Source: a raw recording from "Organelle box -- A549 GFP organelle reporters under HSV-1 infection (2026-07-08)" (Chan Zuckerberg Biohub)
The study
Live A549 human lung adenocarcinoma cells, each well carrying one GFP-tagged organelle marker, are left uninfected or given mCherry-tagged herpes simplex virus 1 (HSV-1) at MOI 3 and filmed on a spinning-disk confocal.

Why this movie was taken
It is one of 32 infected fields (wells B2, C2) with the TOMM20 marker; 18 uninfected fields (A2, D2) are the controls. It was not chosen for what it shows and may be uneventful. This field is from infected well C2. Top left: GFP-TOMM20 (mitochondrial outer membrane), a maximum projection that may not span the whole cell depth. Top right: label-free phase, one plane. Bottom left: the virus's mCherry, which fills infected cells, one plane. Bottom right: Hoechst (DNA), one plane. Seven frames, at 0, 3, 6, 9, 12, 15 and 18 h after virus was added; 0.351 µm per pixel. Cells can move, divide or detach unseen between frames. Fluorescence is reduced in size and shown at gamma 0.7 with fixed contrast; the brightest parts can saturate. Bleaching, drift and focus are not corrected. Fields of one well may overlap and are not independent replicates.

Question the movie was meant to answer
What, if anything, happens to the mitochondria, nuclei, cell shape and viral mCherry signal over 18 h after virus is added?

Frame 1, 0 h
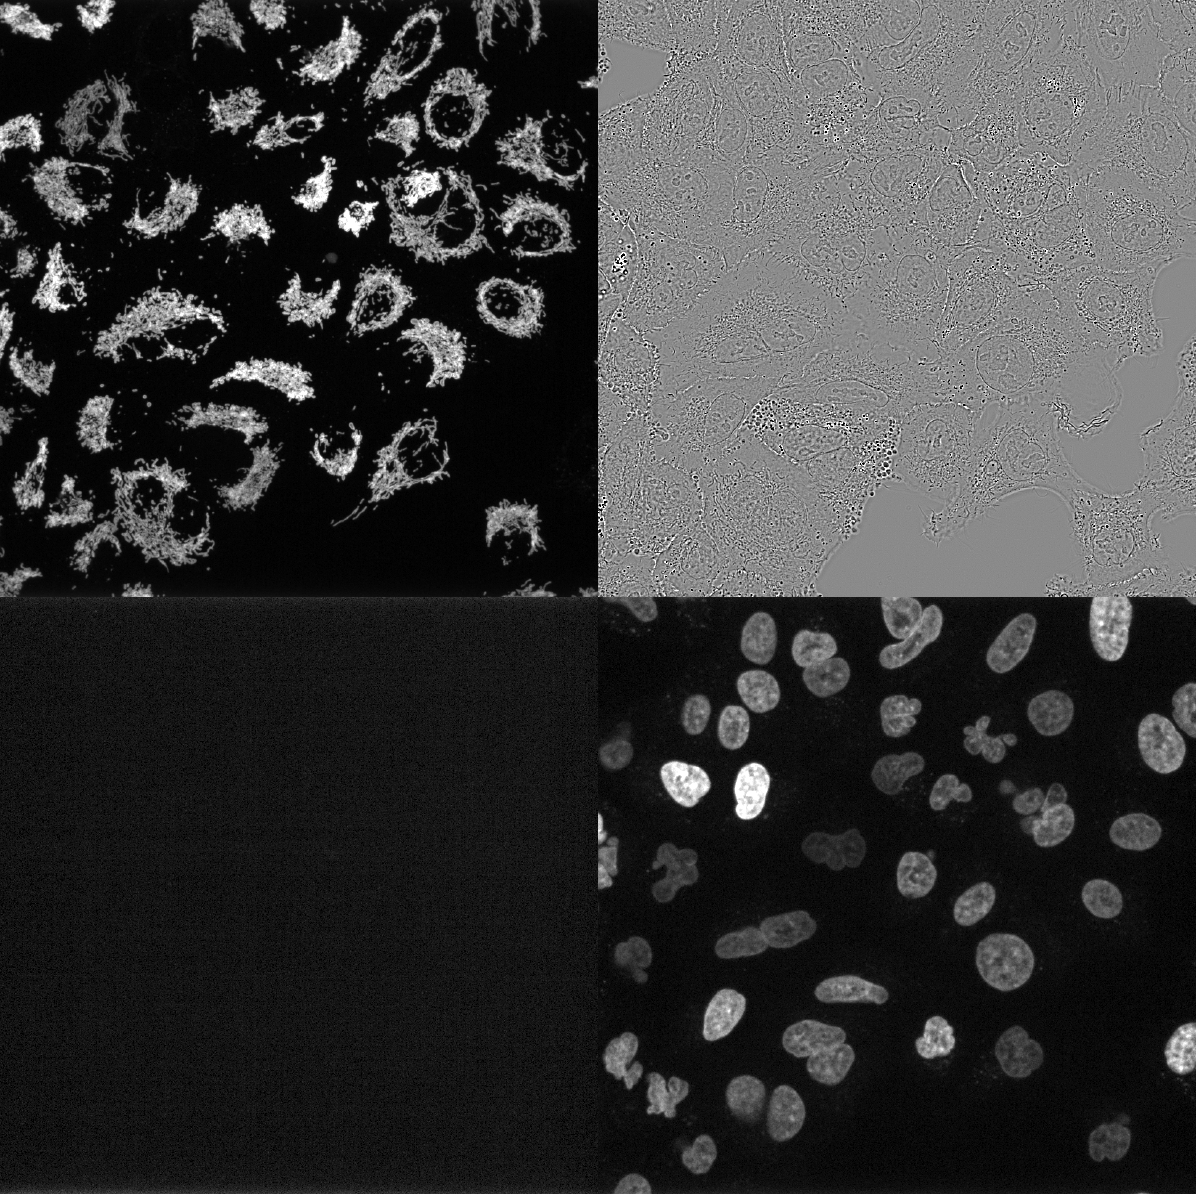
These A549 cells, flattened lung carcinoma epithelial cells, carry GFP on TOMM20, a receptor of the outer-membrane import complex, so the tag outlines mitochondria whether or not they are respiring. Mitochondria normally keep remodelling by fusion and fission while motors move them along microtubules. HSV-1 enters by membrane fusion, its capsids travel along microtubules to nuclear pores, and viral DNA is transcribed and copied inside the nucleus. The experiment asks how that takeover reaches mitochondria, chromatin and cell shape, with mCherry reporting viral gene expression.

At 0 h the cells show no detectable viral expression: mCherry is at background, as expected before incoming genomes have been transcribed, though this cannot tell us which cells have bound virus. Mitochondria form dense networks of threads and short rods, encircling some nuclei and gathered to one side of others, with a few isolated fragments toward the periphery. The cells are spread and attached in a nearly continuous sheet with some open gaps, and a few hold clusters of refractile granules, possibly lipid droplets or vesicles. Most nuclei are smooth ovals with textured chromatin, but several are already lobed or accompanied by small satellite bodies. Those irregular nuclei, and the uneven Hoechst and TOMM20 brightness between cells, are therefore a starting condition that should not later be credited to infection.

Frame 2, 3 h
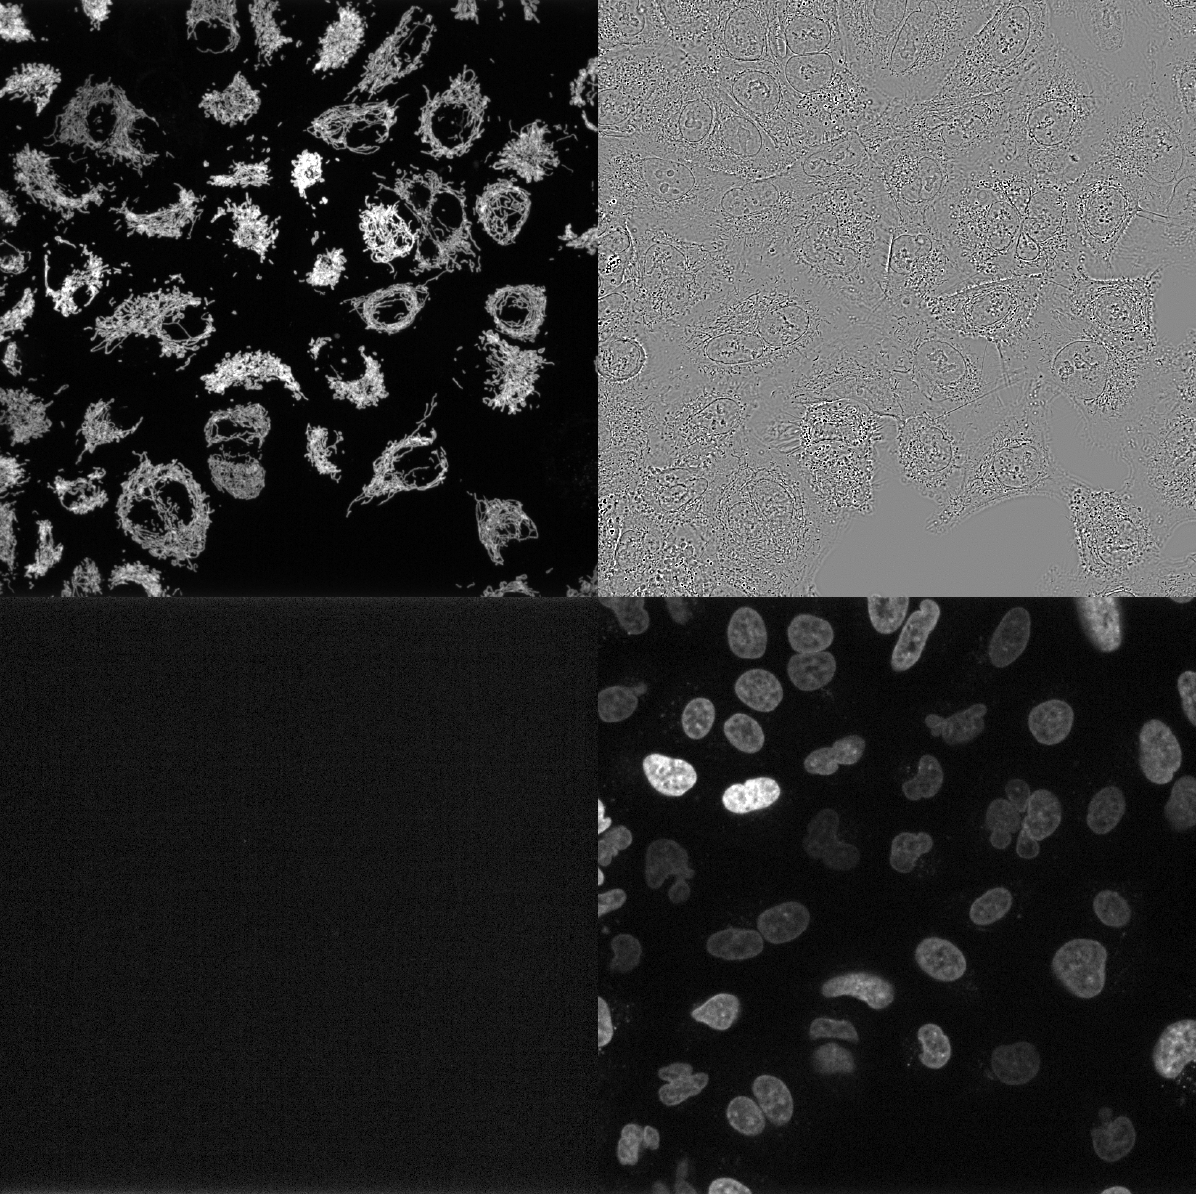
Mitochondria have shifted toward longer, more connected threads in many cells: crowded short rods at 0 h give way to resolvable filaments, some looping around or arching over nuclei, although several compact clumps and peripheral fragments remain. The mean connected strand length has risen by about 30%. This suggests fusion has outpaced fission, probably with microtubule-based spreading. Two other infected fields lengthen by 20 to 30%, whereas three uninfected fields change by no more than about 6%, so recovery from handling is an unlikely cause. Virus entry, immediate-early activity or something else in the inoculum could drive it before mCherry, still at background, becomes detectable. Mitochondria also elongate during HSV-1 infection of mouse fibroblasts (PMC11045090).

The cells remain attached, with no loss of covered area, and have shifted position. The granule-rich pair beside the open gap has drawn into a compact, coarsely textured mass, its mitochondria gathered around two nuclei that now look smaller and flattened; thickening out of the single Hoechst plane could contribute. A neighbour with brighter TOMM20 and a crescent nucleus still has its own separate mitochondrial network. Other nuclei keep their smooth or lobed forms without consistent chromatin rearrangement.

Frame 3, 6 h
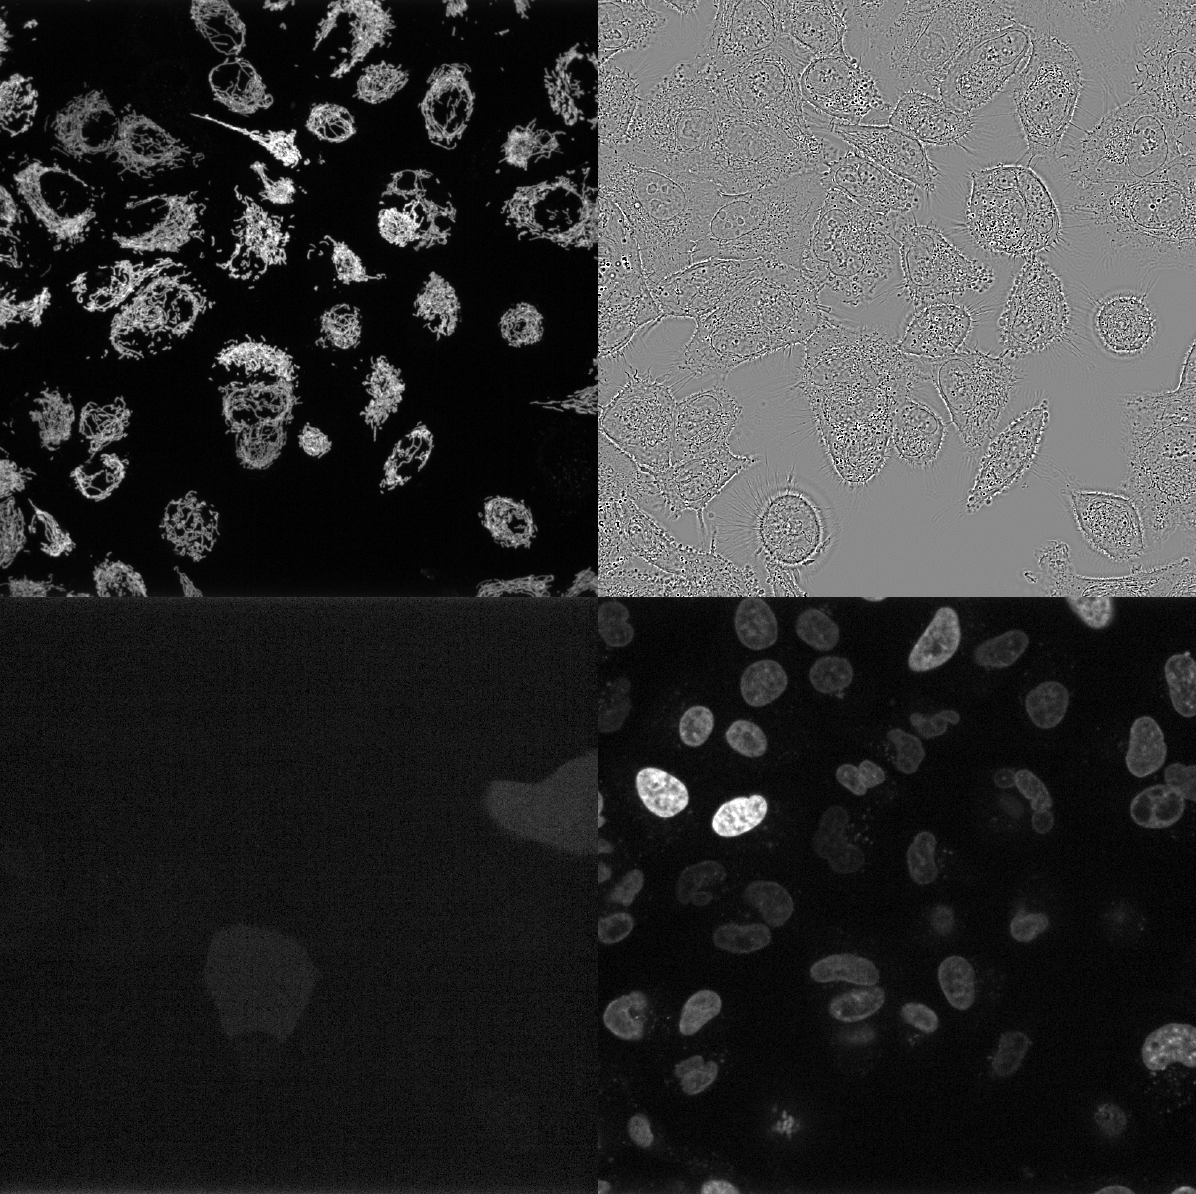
Viral gene expression has become detectable in a minority of cells, about 5 of 43 nuclei: one cell at the field's edge, one in the granule-rich cluster, and a few barely above background. The edge cell's nucleus has rounded Hoechst-poor areas, which could be nucleoli or early viral replication compartments.

The granule-rich mCherry patch probably marks a fusion. It fills, at equal intensity, both the brighter-TOMM20 neighbour and one member of the granule-rich pair, which had separate mitochondrial networks at 3 h; the other member stays almost dark. Their TOMM20 brightness still differs, so mitochondria have not yet mixed. Exact overlap of two cells is less likely.

Many mCherry-negative cells have also contracted, leaving wider gaps, thick margins and retraction fibres. Covered area is falling here and in two other infected fields while uninfected cells fill their gaps, so actomyosin tension or loosening adhesion early in infection is more likely than imaging stress. Beside the open gap, the large cell with paired nuclei seems to have rounded, with separate condensed chromatin clumps and dispersed mitochondria. This favours mitosis, which uninfected cells also show, though abnormal condensation remains possible.

Mitochondrial threads are the longest seen so far, drawn into tighter perinuclear cages as cells narrow. Even the mCherry-positive cells show no wholesale fragmentation.

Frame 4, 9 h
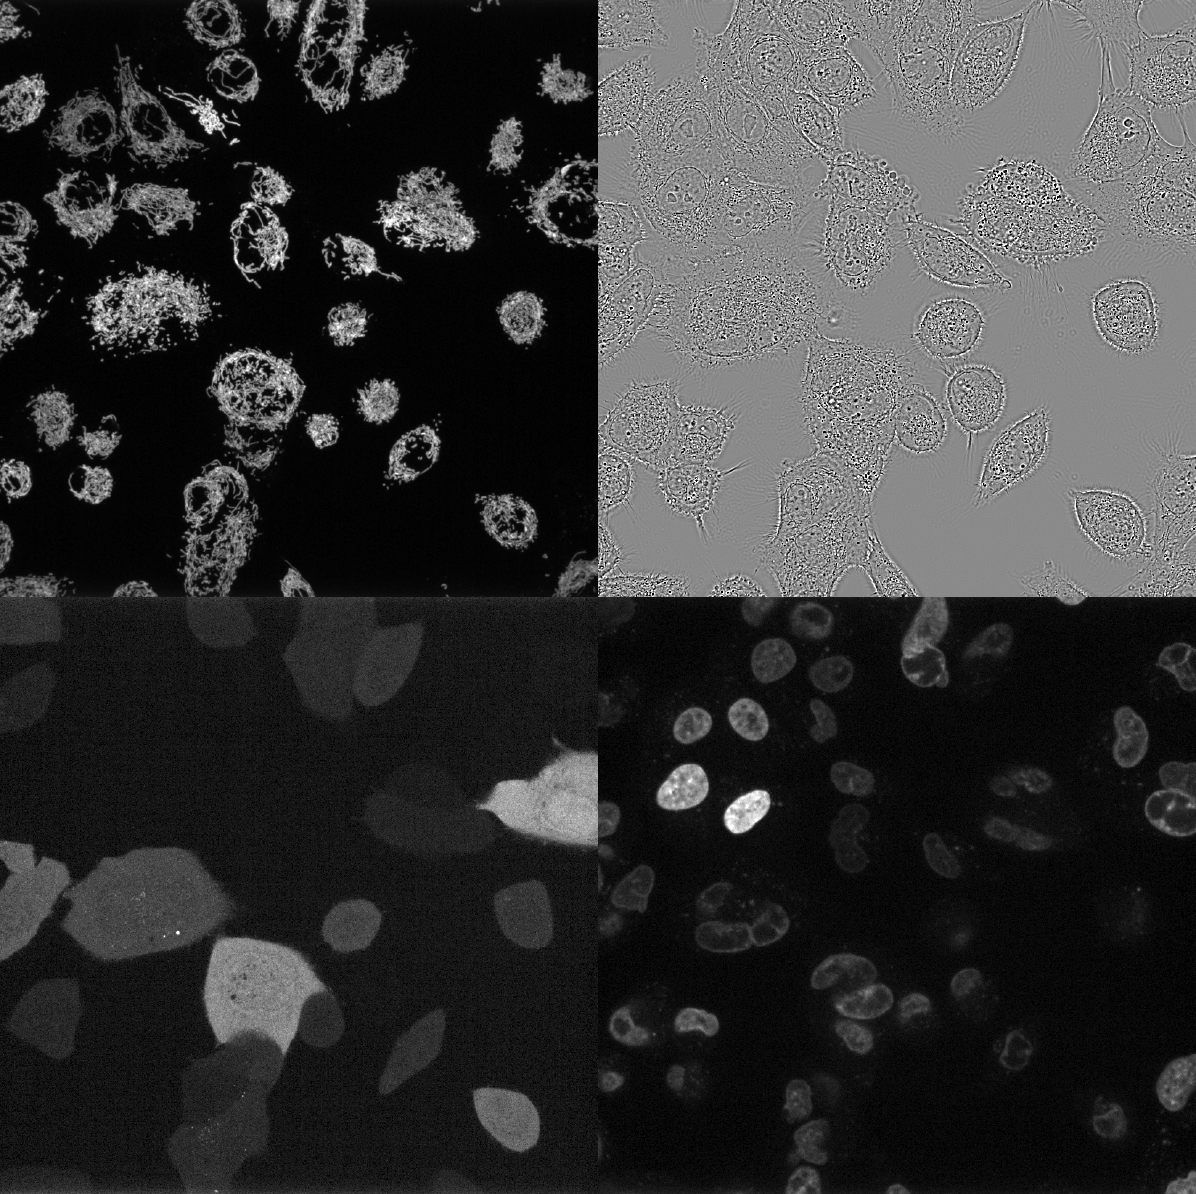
Viral gene expression has spread through much of the sheet: mCherry now fills over half the cells, about 25 of 43 nuclei, at very different levels and is strongest in the two that lit first. This spread fits cells entering the same program at different times, probably from the inoculum, since 9 h leaves limited time for secondary infection. In the edge cell, the Hoechst-poor areas have enlarged and chromatin is pressed to the rim, favouring replication compartments over nucleoli. Similar rimmed nuclei have appeared elsewhere.

Mitochondria are now fragmenting in several mCherry-positive cells, most clearly the large trinucleate mass left of centre, whose mean strand length has dropped to about a third, suggesting fission outpacing fusion. The bright granule-rich cell has shortened less and keeps a mix of rods and threads. Nearby mCherry-negative cells with bright, smooth nuclei keep long threads, supporting a link to infection, although some weakly positive cells do too.

Local cell fusion is probable. The trinucleate mass has one mCherry-filled outline and one continuous mitochondrial field where a binucleate cell and a neighbour had separate networks at 6 h. In the granule-rich cell, one mitochondrial ring now encloses both nuclei and its two halves have converged in TOMM20 brightness, as mixing would produce. HSV-1 glycoproteins can fuse cells, but this is uncommon in infection (PMC5962101).

Where the condensed cell stood, spread cells with interphase nuclei now lie, consistent with completed mitosis or with neighbours moving in; division itself went unseen.

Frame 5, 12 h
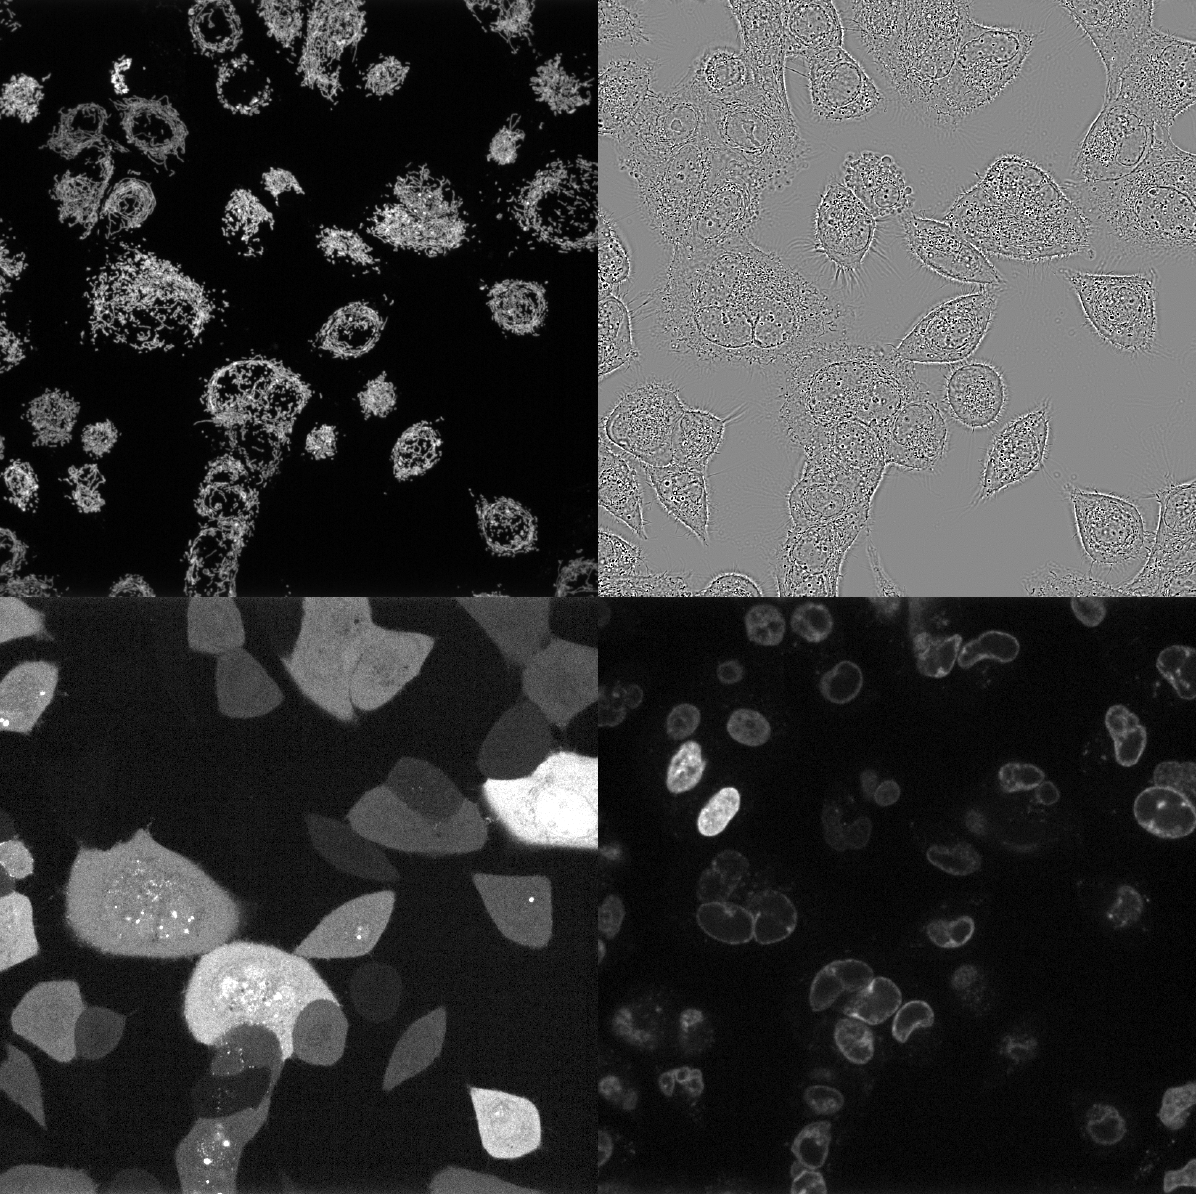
Viral gene expression has intensified and recruited more cells, to about three quarters of nuclei: mCherry has risen in most cells already positive and appeared in several neighbours, although a group at upper left with bright, smooth nuclei remains at or barely above background. Bright mCherry puncta have multiplied in the trinucleate mass, the granule-rich cell and others. Small ones lie between the nuclei and are probably lysosomes or autophagic bodies retaining acid-resistant mCherry; the largest lie within the nuclear outlines, so intranuclear aggregates or viral assemblies are at least as likely for those.

Nuclei of many positive cells have become rounder, with dim interiors and chromatin rims, including all three in the trinucleate mass, whose combined area has grown by more than half since 9 h. Expanding replication compartments would do this. Many touching cells keep sharply different mCherry levels, so fusion is local rather than widespread.

Mitochondria have broken into dots and short rods in additional positive cells, notably an upper ring-shaped network and the edge cell, while the upper-left group keeps fine threads. Yet some positive cells retain filaments, so fragmentation does not simply track mCherry. Formerly rounded positive cells have re-spread into spindle or angular shapes, showing that contraction can reverse despite infection.

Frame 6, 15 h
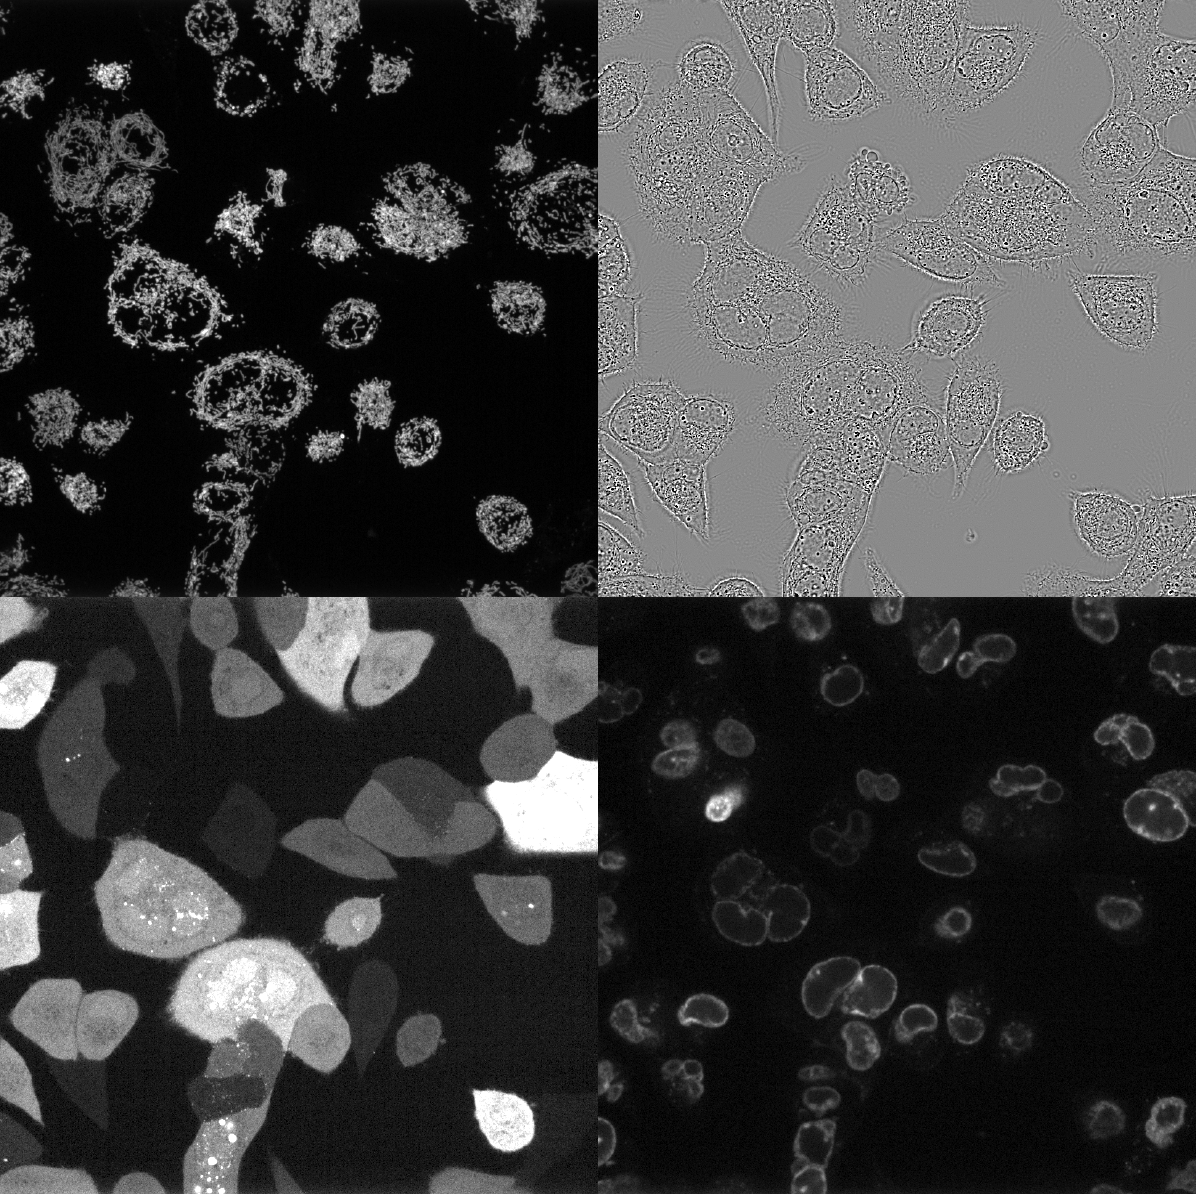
Infected cells are moving deeper into the lytic program. mCherry has risen further in most positive cells, and another weak cell has appeared near the centre. In the formerly negative upper-left group, one new mCherry-filled outline spans two nuclei at equal intensity and holds a single mitochondrial network, where two separate networks lay at 12 h. This again favours local fusion. One of those nuclei was among the brightest in Hoechst and has lost most of its in-plane signal, through chromatin change, tilt or both. The pair keeps mitochondrial threads, so here fragmentation lags viral expression.

A neighbour in the group does the opposite: its mitochondria have broken from long threads into short pieces while its mCherry is barely above background, and its bright nucleus has become small and compact. Condensation or early death is likely, although tilt or focus could contribute to the nuclear change.

The granule-rich cell's nuclei have swollen further, while those of the trinucleate mass have largely levelled off with thin chromatin rims. Mitochondria form coarse rings around both sets, probably displaced by nuclear growth together with cytoskeletal rearrangement. mCherry is enriched in the granule-rich cell's nuclei, perhaps through nuclear retention.

Two positive spindle cells have contracted, while a rounded, weakly positive one has elongated, so shape change remains bidirectional.

